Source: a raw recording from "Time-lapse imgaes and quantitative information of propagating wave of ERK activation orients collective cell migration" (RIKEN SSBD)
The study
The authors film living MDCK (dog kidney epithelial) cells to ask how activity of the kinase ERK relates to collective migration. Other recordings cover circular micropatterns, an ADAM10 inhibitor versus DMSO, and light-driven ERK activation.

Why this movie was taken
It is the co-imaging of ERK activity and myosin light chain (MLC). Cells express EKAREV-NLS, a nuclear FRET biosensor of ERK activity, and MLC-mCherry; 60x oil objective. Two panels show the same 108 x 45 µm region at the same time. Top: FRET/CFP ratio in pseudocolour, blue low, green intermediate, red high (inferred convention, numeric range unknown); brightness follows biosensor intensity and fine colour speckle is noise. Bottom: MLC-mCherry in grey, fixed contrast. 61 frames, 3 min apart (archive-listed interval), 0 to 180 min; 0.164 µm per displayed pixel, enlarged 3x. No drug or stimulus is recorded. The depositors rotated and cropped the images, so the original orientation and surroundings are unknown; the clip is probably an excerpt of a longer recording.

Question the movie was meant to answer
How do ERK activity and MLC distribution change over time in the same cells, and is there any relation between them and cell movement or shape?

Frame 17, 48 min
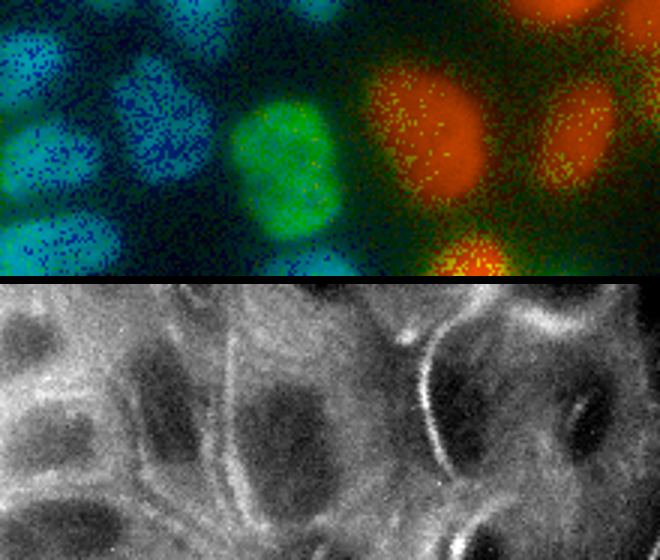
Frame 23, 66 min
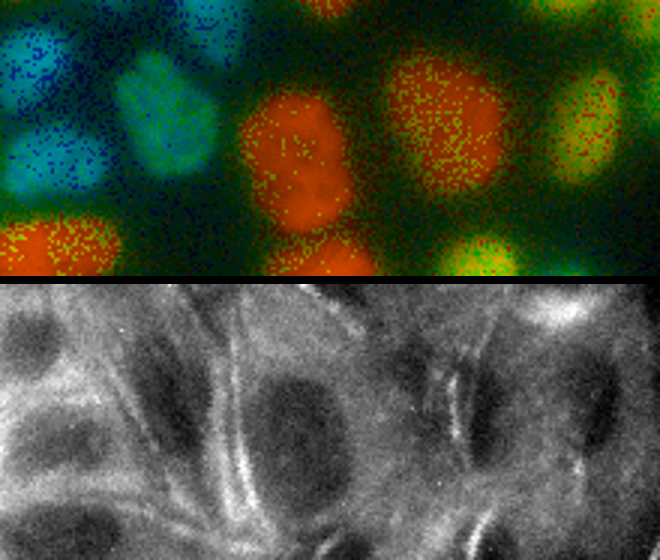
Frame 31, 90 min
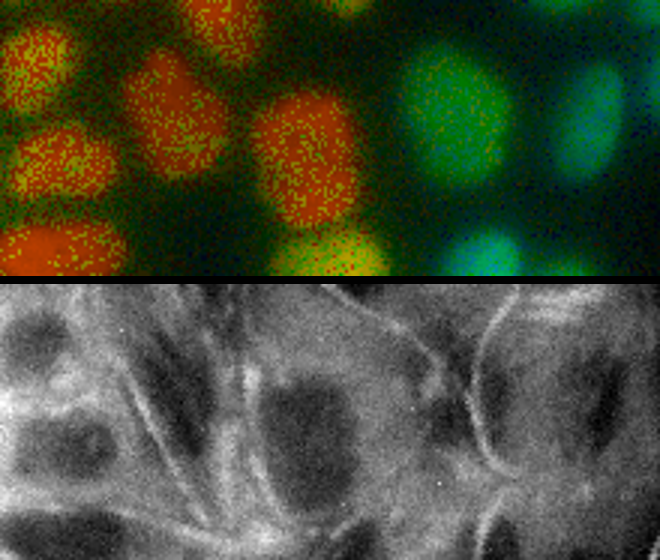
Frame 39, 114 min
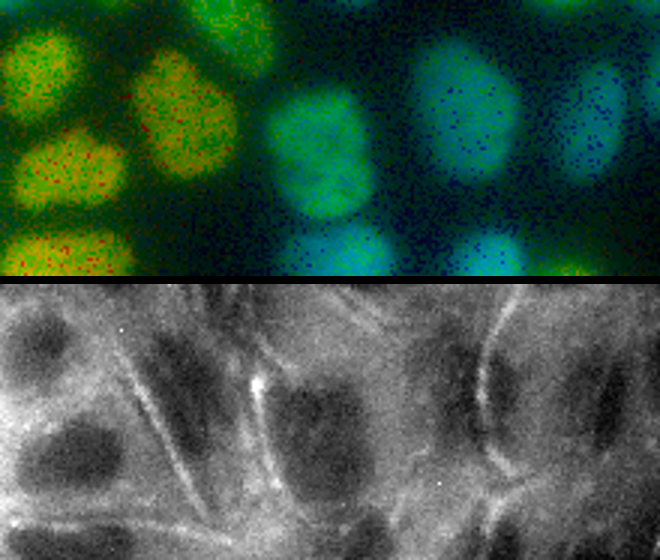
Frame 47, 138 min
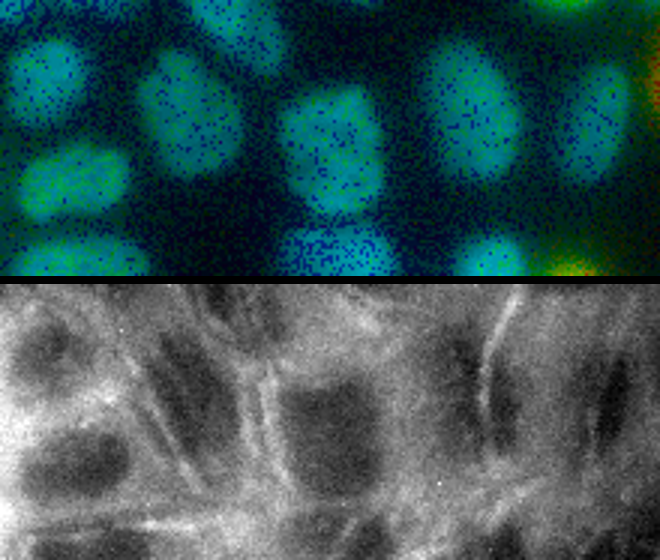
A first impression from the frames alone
Deep cells switch ERK off nearly together despite staggered switch-on. Seen: deep cells turn on one after another between about 63 and 90 min, but fade together from about 105 and are low by about 138–144. The last to fire therefore have the shortest pulses. Established: ERK pulses are usually ended by negative feedback within each cell. Inference: that alone predicts a switch-off order copying the switch-on order, so pulse end may instead follow loss of a shared signal, such as ligand or tissue stretch. The wave's back would then be a collective event that travels differently from its front.

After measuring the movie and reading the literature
Late-firing cells have shorter ERK pulses
In one island of kidney cells, and in a small group of cells in a second movie, a cell that switched ERK on later than its close neighbours tended to have a shorter pulse than a fixed timer would give; a third movie did not settle it.

The first test to state is the one that failed: the second testable movie, position12, did not give a significant result (slope 0.75-0.79, null 0.92-0.95, p=0.22). The causal tests, ligand or receptor imaging, EGFR inhibition in mid-pulse, and brief optogenetic input to single cells, cannot be run on these data.

What is seen. In the main movie, four of five deep cells switch ERK on over 26 min yet fall through mid-scale within 5 min, at 122-127 min; the fifth falls at 114. Three of four shallow cells end together at 76-78 min. Cells E and F do the opposite. Duration-shuffle p values are about 0.02, optimistic because the group was picked after the fact. Over these 11 nuclei the wave's back is less ragged than its front, at similar mean speed. That does not generalise: among neighbours in both other movies off-times are more scattered than on-times.

A narrower statement holds in Figure1G, one island. If each cell ran a fixed timer from ERK onset, a cell firing 10 min after its neighbours should stop about 10 min after them. It stops about 4-6 min after (217 or fewer of 250 pulses; slope 0.38-0.55, null 1.07-1.09). The shortfall remains after adjusting for peak height, depth and nuclear size. Pairs 20-40 um apart keep about 70% of their delay and pairs beyond 60 um keep all of it. The closest pairs, under 20 um, and those at 40-60 um have intervals that include no effect. The within-cell estimate is not significant in one of four versions.

Could handling of the data produce it? The main clip is a cropped, rotated excerpt in eight colours with a capped red. No global step explains it, since shallow and deep cells fall 45 min apart. Figure1G was top-hat filtered by the depositors; a large filter kernel could couple neighbours' apparent off-times. That is untested. My shuffles also break any spatial correlation of durations, so their p values are too small if durations are locally alike for other reasons.

What is inferred. Ligand or stretch shared among neighbours might sustain early cells and then fall for all. An almost equally good account is that receptor loss starts in all neighbours when ligand arrives, while ERK onset is delayed by a variable time. EGFR down-regulation is documented in these cells. Nothing here separates the two.

The source, Aoki et al. 2017, was not readable. The nearest paper opened, PMC4337632, measures pulse duration and peak-based speed; in passages read, it does not relate pulse length to firing order among neighbours. That relation is what is left as possibly new.

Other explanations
1) Clock started by ligand arrival, not ERK onset (~30%): neighbours see ligand together and begin EGFR loss or feedback; all-or-none ERK onset comes after a variable delay, so late pulses are shorter with no loss of signal. For: PMC8548211 attributes decline after added ligand mainly to EGFR down-regulation. Weakly against: J and K show no ERK pre-rise while G and H are on. Not excluded.
2) Processing or tracking artefact (~12%): the Figure1G ratio was top-hat filtered by the depositors; if the filter kernel spanned several nuclei it could lower a cell's value when its neighbours are high and couple their apparent off-times. Kernel unknown; not tested. Merged nuclei or swapped tracks: strict filters do not remove the effect.
3) Weaker input to late cells, so smaller and shorter pulses (~10%). For: lower displayed peak in K. Against: rho of lateness and peak only -0.11 to -0.18; survives adjustment.
4) Fixed cell traits or position (~8%). Within-cell estimate -0.59 to -0.76 (loose filter), but -0.44+-0.21 and -0.31+-0.20 (strict; 70-71 cells), the last not significant. So not excluded.
5) An independent fixed timer started by ERK onset as the whole account: contradicted in Figure1G unless rival 2 holds; not excluded in position12.

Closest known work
Nearest opened: PMC4337632 (passages): mouse-skin ERK bursts, per-cell duration 47+-15 min, burst duration 30.5 min, speed from peak times by symmetric sine fits. Same: per-cell pulse timing in a spreading ERK wave. Left as new: dependence of pulse length on firing order among neighbours.
PMC8548211 (passages): same MDCK wave system; durations of about half an hour pooled by genotype; EGFR down-regulation after ligand. Not related to firing order in passages read.
PMC7935486 (passages): cochlear ERK waves with stretch feedback; quotes 2.5 um/min in MDCK.
PMC11308913 (passages): ARCOS tests collective events against randomised activity, not switch-off given switch-on.
PMC9573968 (review passages); PMC12377714 and PMC7892579 gave only references.
PMC12395394: not opened; abstract describes an excitable tissue model with stretch feedback.
Eight searches ran (31 in all returned lists); checks were refused, limit reached.

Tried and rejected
Withdrawn: 'the wave's back is smoother than its front' as a general statement; true of 11 nuclei in main, reversed in 2 of 2 other movies.
Complete collective switch-off: not supported; local off-time SD is 13-16 min in Figure1G and 15-16.5 in position12, against 6.8 when shared off-times were imposed on position12 pulses. The slope alone does not reject it in Figure1G: some estimates (0.31-0.41) lie near that control's 0.28.
Different front and back mean speeds: not supported in main.
One global focus or lamp step: rejected.
Abrupt contraction: none in coarse spacing; MLC and strain not measured.
Position12 as replicate: not claimed. Durations drift with time (rho -0.4), and 50-100 um pairs are also low (0.55-0.59), so no clear decay with distance.
Tests not run: influence of the top-hat filter; a null preserving spatial correlation of durations; perturbations.

